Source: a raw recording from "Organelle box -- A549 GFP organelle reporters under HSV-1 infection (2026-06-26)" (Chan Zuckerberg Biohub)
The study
Live A549 human lung adenocarcinoma cells, each well carrying one GFP-tagged organelle marker (NPM1, H2BC21, SLC3A2, ACTB, G3BP1 or CLTA), are left uninfected or infected with mCherry-tagged herpes simplex virus 1 (HSV-1) at MOI 3 and imaged on a spinning-disk confocal.

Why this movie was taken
It is one of 32 infected fields (wells B6, C6) with the CLTA marker; 9 uninfected fields (well A6) are the control. The collection records organelle markers over time with and without infection; this field was not chosen for what it shows. Top left: GFP-CLTA (clathrin-coated vesicles), a maximum projection that may not span the cells' whole depth. Top right: label-free phase reconstructed from brightfield, one plane. Bottom left: viral mCherry, which fills infected cells, one plane. Bottom right: Hoechst (DNA), one plane. Seven frames, at 0, 3, 6, 9, 12, 15 and 18 h after virus addition; 0.352 µm per pixel. Fluorescence has fixed contrast and gamma 0.7; the brightest parts can saturate. Bleaching, drift and focus are uncorrected. Cells can move, divide or detach unseen between frames.

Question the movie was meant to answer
Over 18 h after HSV-1 is added, do the clathrin marker, cell shape, viral mCherry and nuclear DNA stain change, and if so when and in which cells?

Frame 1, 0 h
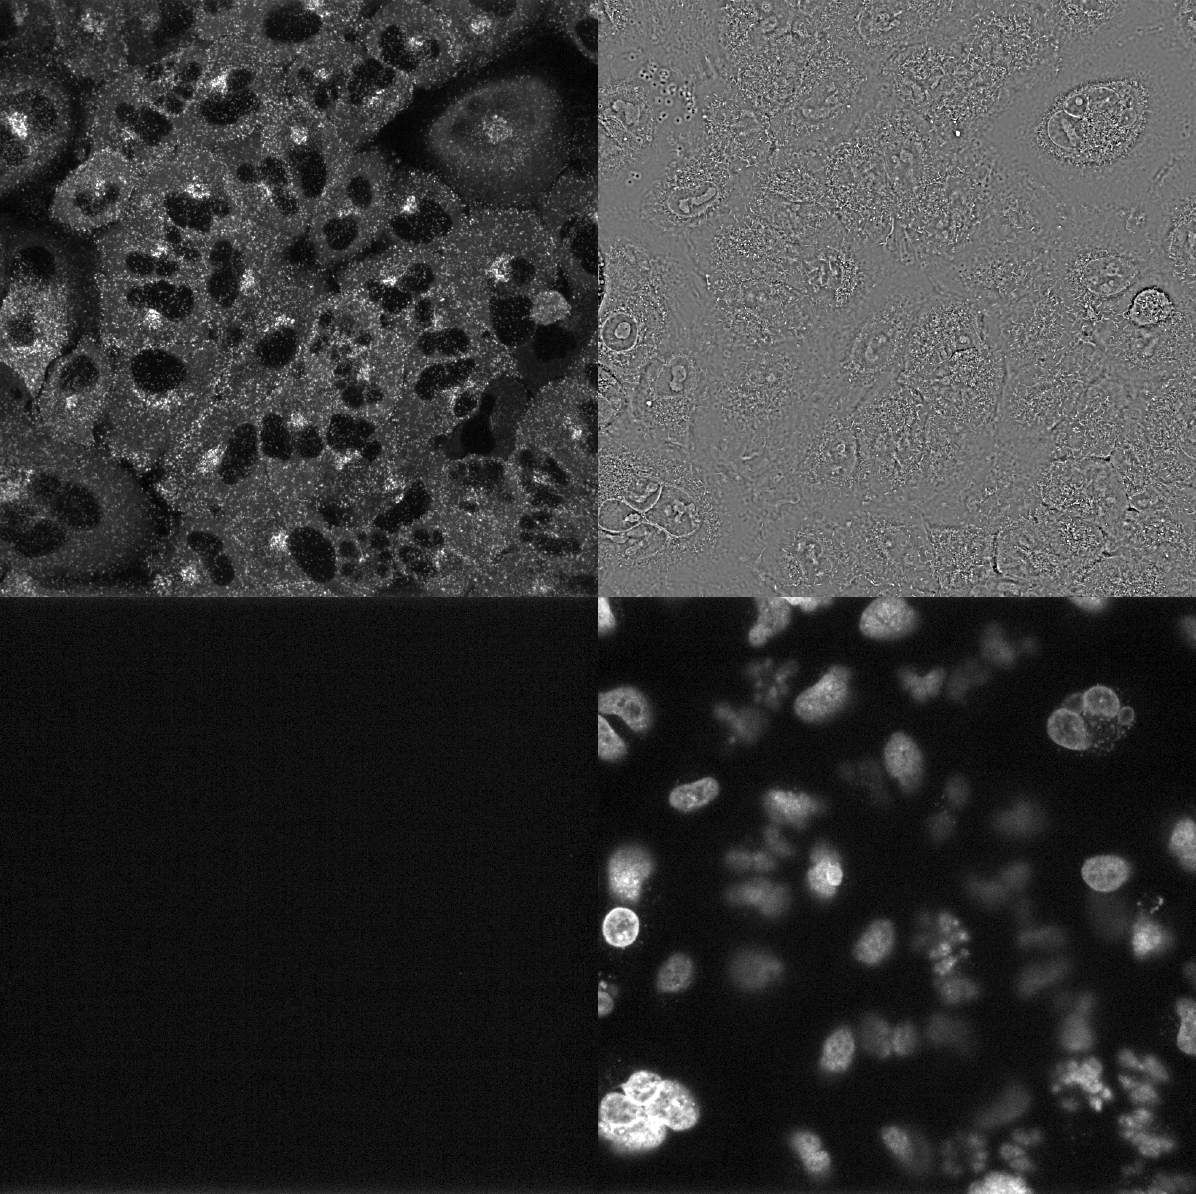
These A549 cells are running ordinary clathrin traffic, with no detectable viral gene expression yet. Clathrin light chain A joins heavy chains in lattices that bend membrane into coated vesicles, at the plasma membrane for endocytosis and at the trans-Golgi network and endosomes for sorting. GFP-CLTA fits both pools: fine puncta are scattered through most cells, and a brighter cluster sits beside many nuclei, probably Golgi and recycling endosomes. The diffuse haze is probably unassembled clathrin plus out-of-focus coats, and nuclei exclude it.

HSV-1 delivers its DNA to the nucleus, where genes are expressed in a cascade and genomes replicate. New capsids leave the nucleus and are wrapped in membranes derived from the trans-Golgi and endosomes, so infection could disturb the very compartments this marker labels. The mCherry panel is blank, as expected before viral protein accumulates; it cannot show whether particles have bound or entered.

The monolayer is mostly flat and spread, but it is not uniform. Many nuclei are lobed or broken into clusters of small bodies, seen both as Hoechst and as gaps in clathrin, which suggests earlier faulty divisions. A few cells are very large, and one is small and rounded. These abnormalities precede any viral effect, so later changes must be judged cell by cell.

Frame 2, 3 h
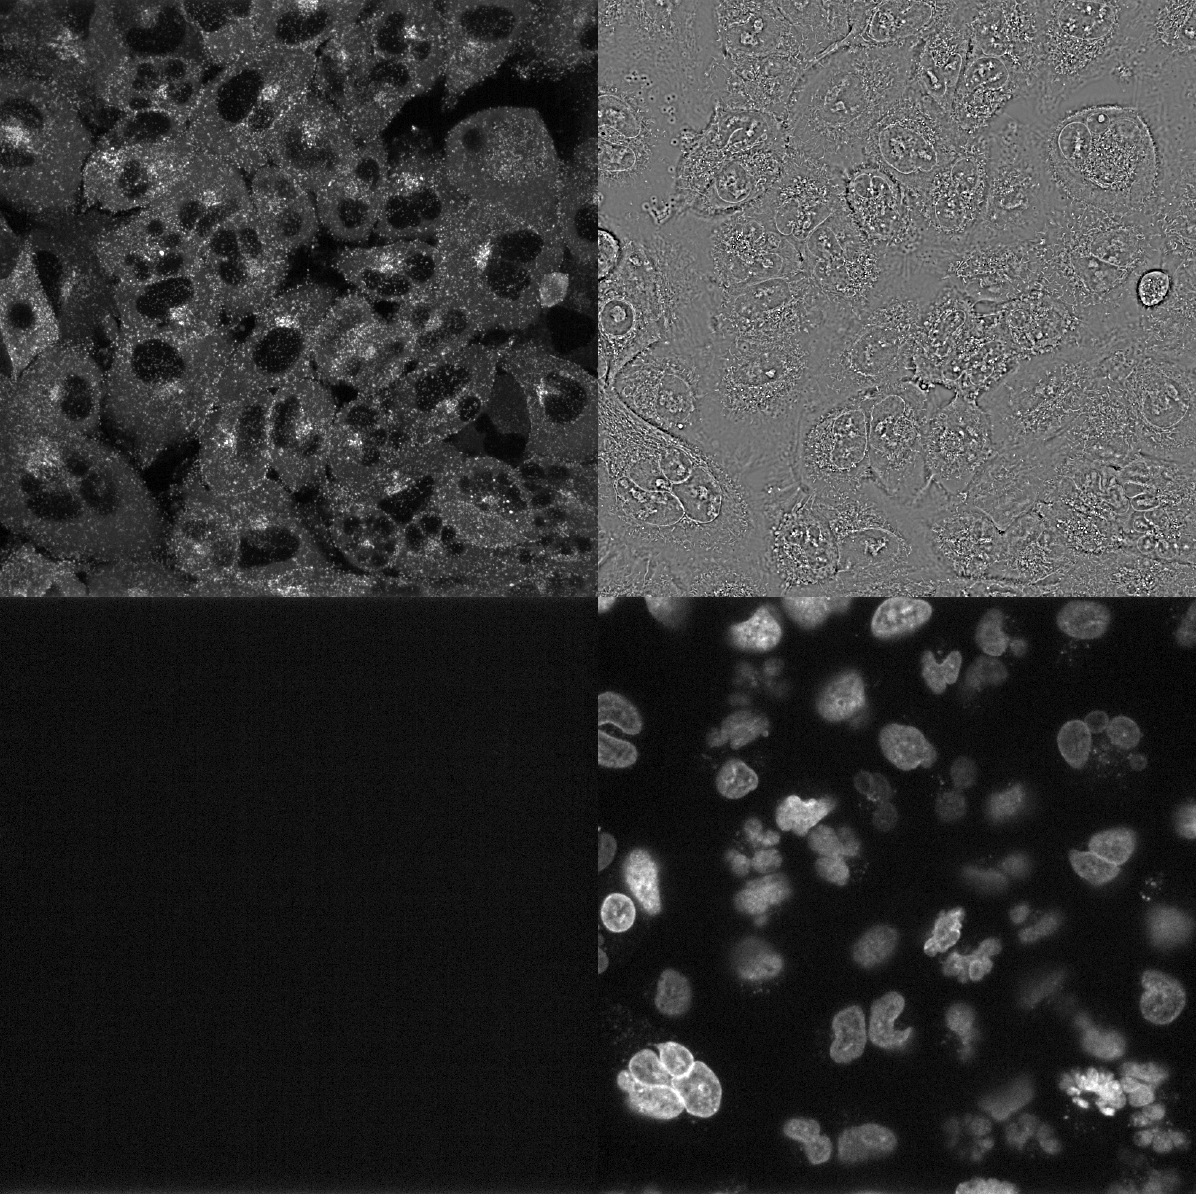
The cells are just beginning to draw in and probably to thicken around their nuclei, before any viral reporter is detectable. Phase relief is about a fifth stronger, with more distinct margins and granular bodies, but the sheet has barely parted: cell-free area goes only from about 3% to 4%. At the left edge, a broad cell with a single round nucleus has contracted into a narrow, angular shape. Rearranged actomyosin and weakened adhesion could produce this within 3 h. Uninfected cells in two control fields were spreading instead, and their phase relief rose by only 2–6%, so incoming virus or its earliest gene products probably contribute; those cells started much sparser, so the comparison is not exact.

mCherry remains blank. HSV-1 immediate-early genes are usually active by now in other work, so the reporter may simply lag; infection is not excluded.

Clathrin still forms puncta and juxtanuclear clusters, so its coats have not broadly disassembled. Hoechst shows sharper nuclear outlines, partly a focus effect, but no nucleus is clearly hollowed; lobed nuclei persist.

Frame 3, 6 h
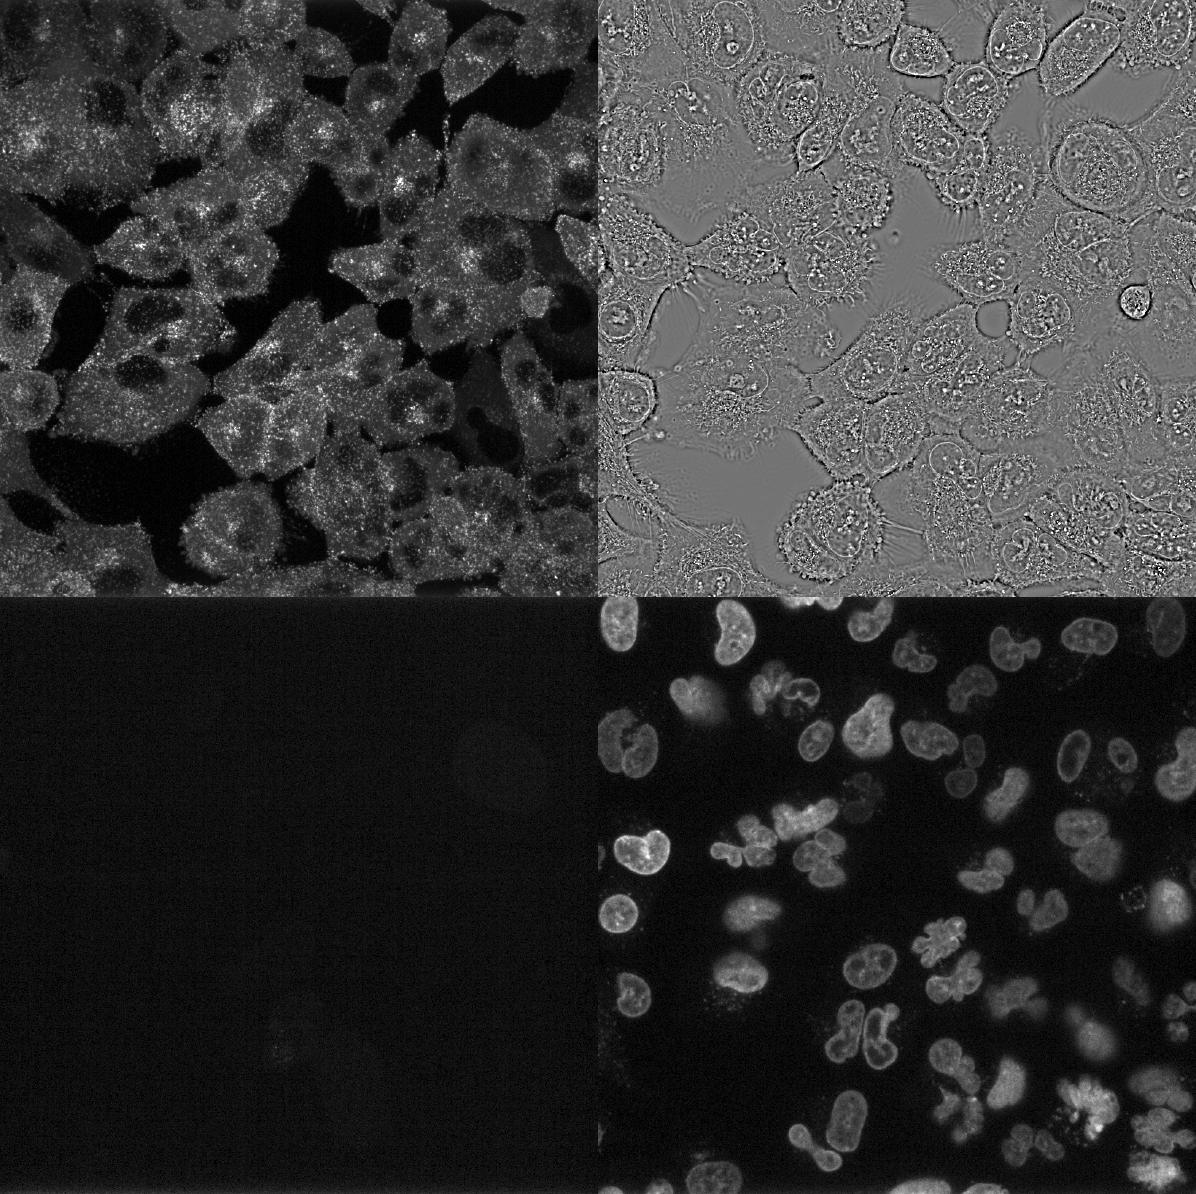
The first cells are now detectably expressing viral genes, and their nuclei are being reorganised. Very faint mCherry fills the broad, multinucleate cell near the upper right and a few cells below the centre, including one with a bent nucleus, where a small cluster of faint foci has already formed beside the nucleus. In these two cells, Hoechst has thinned inside the nuclei and persists as a rim, leaving dark hollows where DNA stain was more even at 3 h. Expanding HSV-1 replication compartments are known to push host chromatin outward, from about 4 h in Vero cells [PMC6832731]; that probably explains the hollows, although this plane cannot identify viral DNA and nucleoli can also exclude Hoechst. Only milder rims appear in some nuclei without clear mCherry.

Retraction is now plain across the field: gaps have grown from about 4% to 16% of the area, and fine retraction fibres fringe the margins. Uninfected sheets are still closing at this age, so the pulling back goes with infection. The large cell with four bright nuclei at lower left is no longer there, having detached or moved unseen.

Clathrin puncta persist, including in mCherry-positive cells. Some juxtanuclear clusters look looser, but cell rounding could cause that.

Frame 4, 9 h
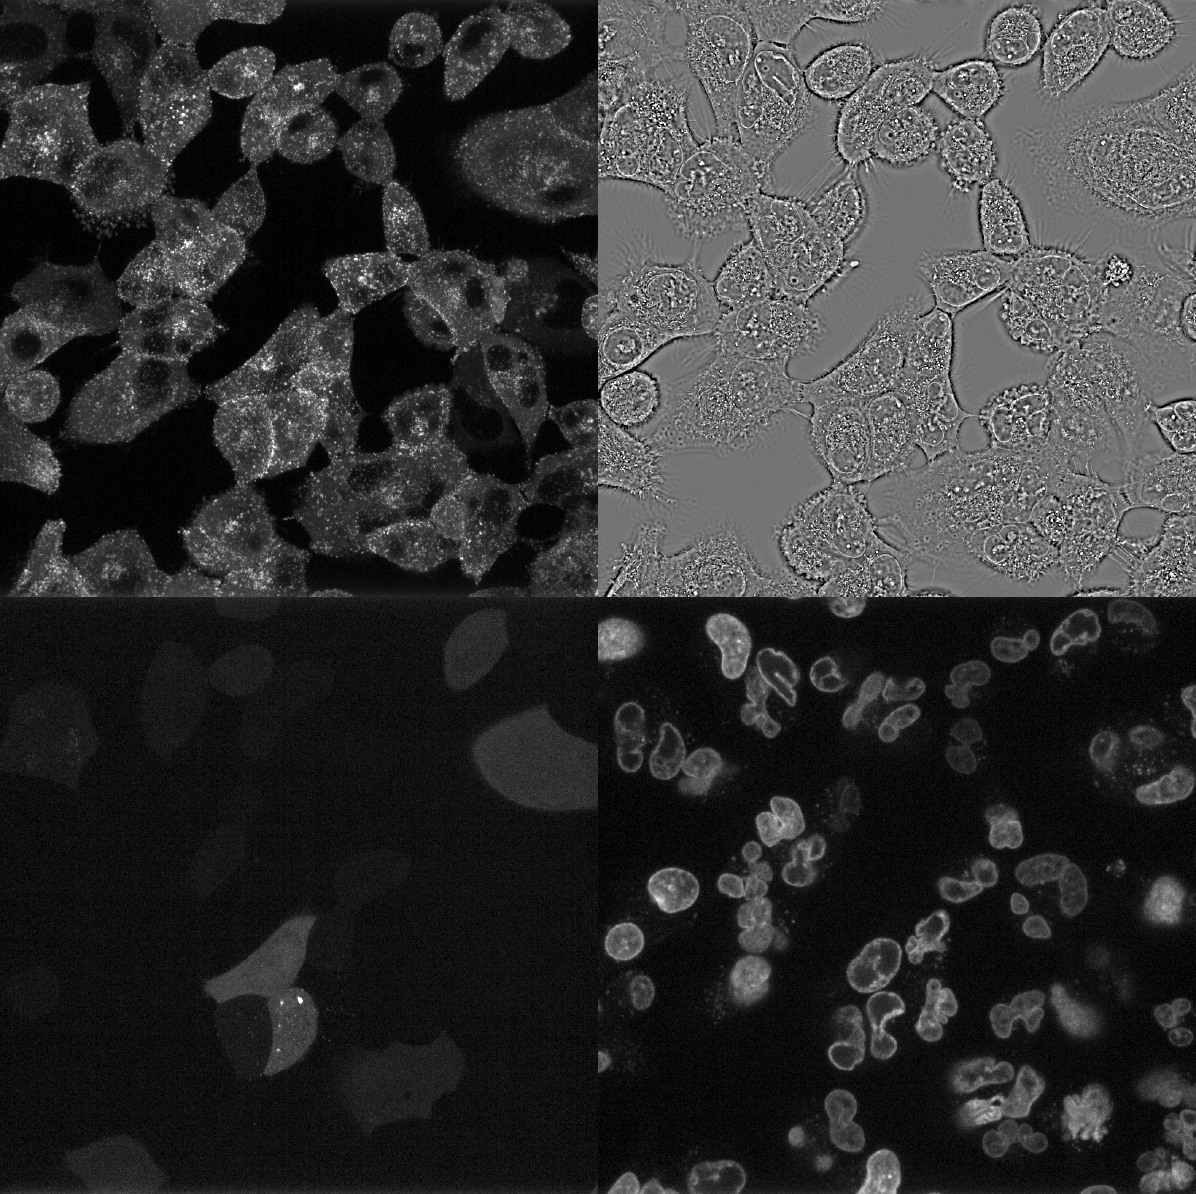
Viral gene expression has broadened from a few barely detectable cells to about sixteen, but unevenly. Two neighbours in the central cluster are among the brightest, while the cell wedged between them is only dimly positive. Foci that were barely visible in the bent-nucleus cell at 6 h are now bright, perhaps accumulated viral protein, though their compartment is unclear. Differences in virus dose or timing of gene expression could explain the spread.

Nuclear reorganisation has advanced with it. Many mCherry-positive cells now show Hoechst pressed into thin rims or strands around dark hollows, strengthening the case for expanding replication compartments. The dim neighbour's nucleus is hollow too, so hollowing does not scale with reporter brightness.

Gaps now take up about a third of the field, and spread cells have narrowed into ovals and wedges, joined by slim contacts. Some broad mCherry-positive cells stay flat, so rounding does not simply follow reporter level.

Clathrin coats persist, but their compact juxtanuclear gatherings are breaking up: about nine remain of twenty at 6 h, whereas uninfected cells keep theirs. Puncta are more evenly scattered in the bent-nucleus cell and its dim neighbour, yet the bright elongated cell keeps its cluster, so sorting compartments are probably dispersing, not uniformly.

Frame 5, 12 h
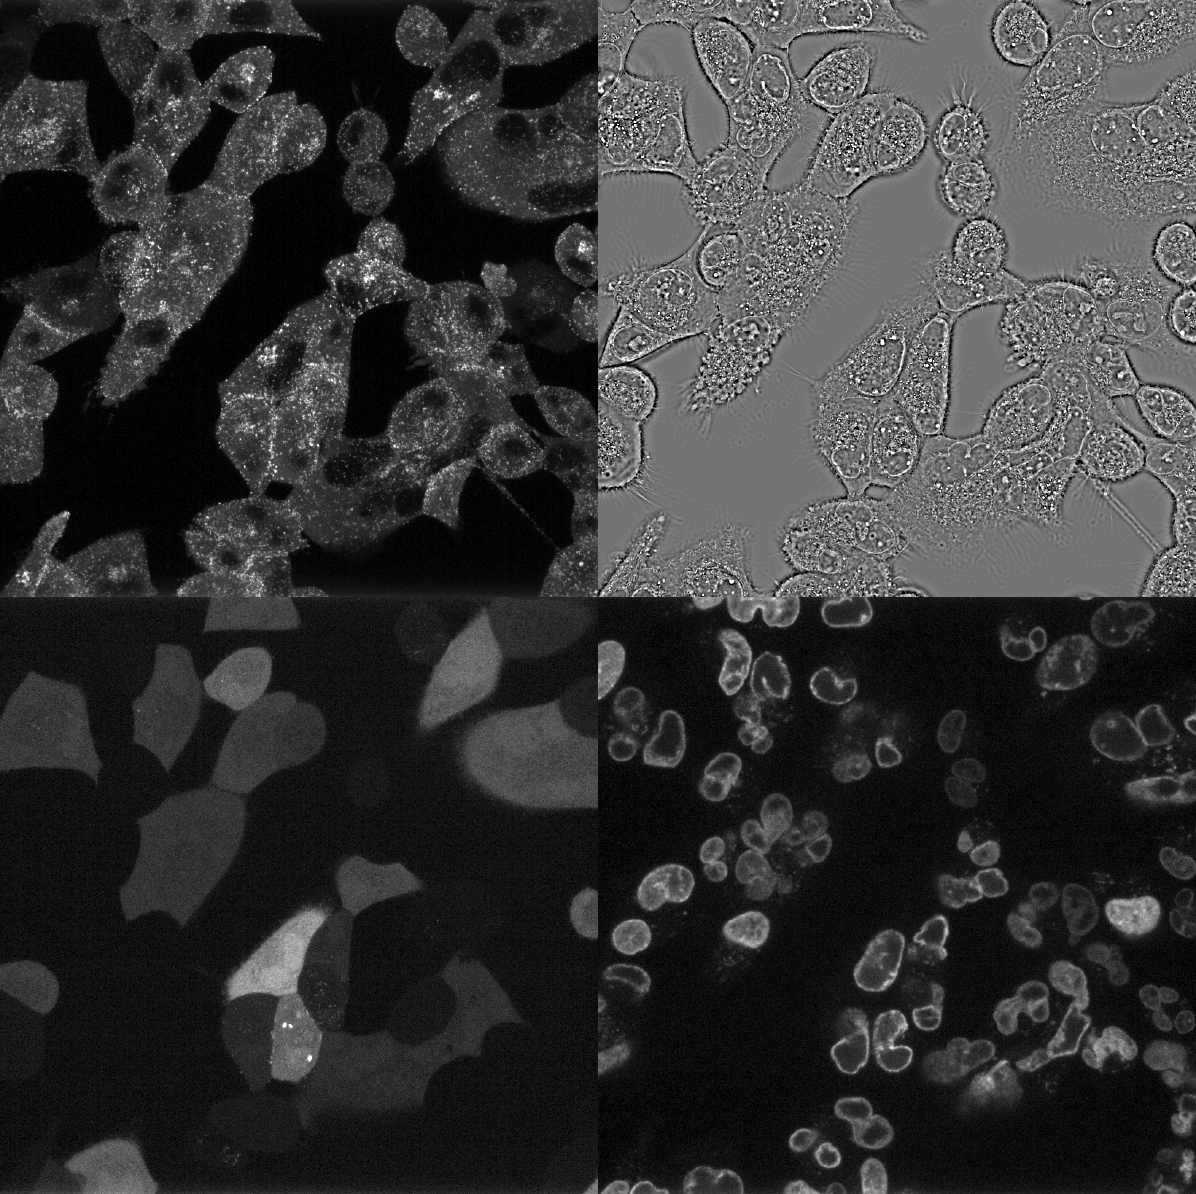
Viral gene expression is intensifying and reaching more cells, with mCherry now covering about a third of the field, up from an eighth. The elongated central cell is brightest, and its dim neighbour has risen modestly. Delayed onset or slower expression after the first inoculum could explain latecomers; spread from earlier-infected cells is also possible.

Clear Hoechst rims have spread from about a fifth of measurable nuclei to nearly half, including the bent-nucleus cell's, whereas several negative cells at left and right keep textured, filled nuclei. The round cell left of centre already has a rimmed nucleus with mCherry barely distinguishable from background, so nuclear change can precede a clear reporter.

A compact group left of centre has become one broad body with many nuclei. At 9 h only one oval cell and a fainter narrow one in that group held mCherry, beside negative neighbours; now the reporter is even throughout and no clathrin-lined boundary is visible inside. Cell fusion by viral glycoproteins is the likeliest reading, although it is rare with wild-type HSV-1 [PMC5962101] and the merging itself fell between frames. Elsewhere cells change shape both ways: the upper-right oval has stretched into a diamond.

Clathrin puncta and several juxtanuclear clusters persist, including the elongated cell's, so strong viral expression has not dismantled its coats.

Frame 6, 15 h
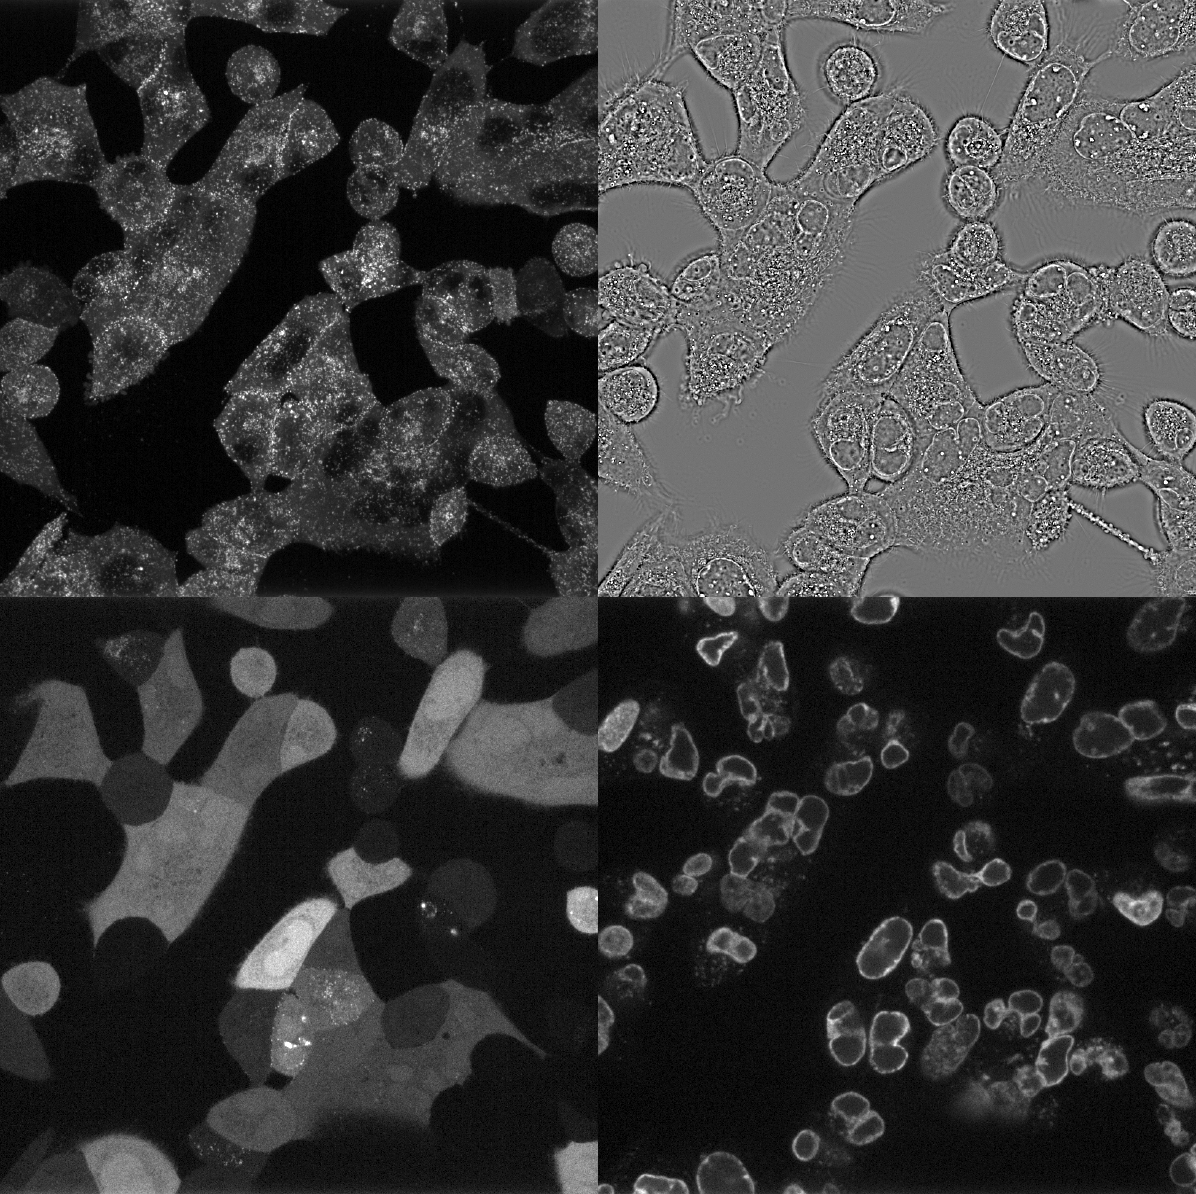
Viral gene expression is still rising, and differences between neighbours are now sharp. mCherry is higher in most positive cells, and the paired cells above the broad multinucleate body have changed places: the right one, slightly dimmer at 12 h, is now about half again brighter, with a clear step between them. Such steps mean their cytoplasms have not mixed, so fusion has not joined those pairs, in contrast to the evenly filled multinucleate body beside them. That body also keeps a sharp border against its dimmer neighbours, so any fusion is local.

In the elongated cell, mCherry fills the hollow nucleus more brightly than the cytoplasm, probably because the reporter diffuses in and host DNA stays at the rim. Rims also look clearer in the multinucleate body.

One focus in the bent-nucleus cell has lengthened into a bar, its upper neighbour has brightened about fivefold and fills with fine foci, and puncta stand out in several cells with little diffuse mCherry; endocytosed debris, lysosomal reporter or viral assemblies could each explain them.

The oval positive cell near the top has rounded into a ball, but dim and nearly negative cells are round too. Clathrin puncta persist, though the elongated cell's juxtanuclear cluster now looks looser, as do most others: only a handful of compact clusters remain in the field. Uninfected cells of this age keep theirs, consistent with late sorting-compartment dispersal.

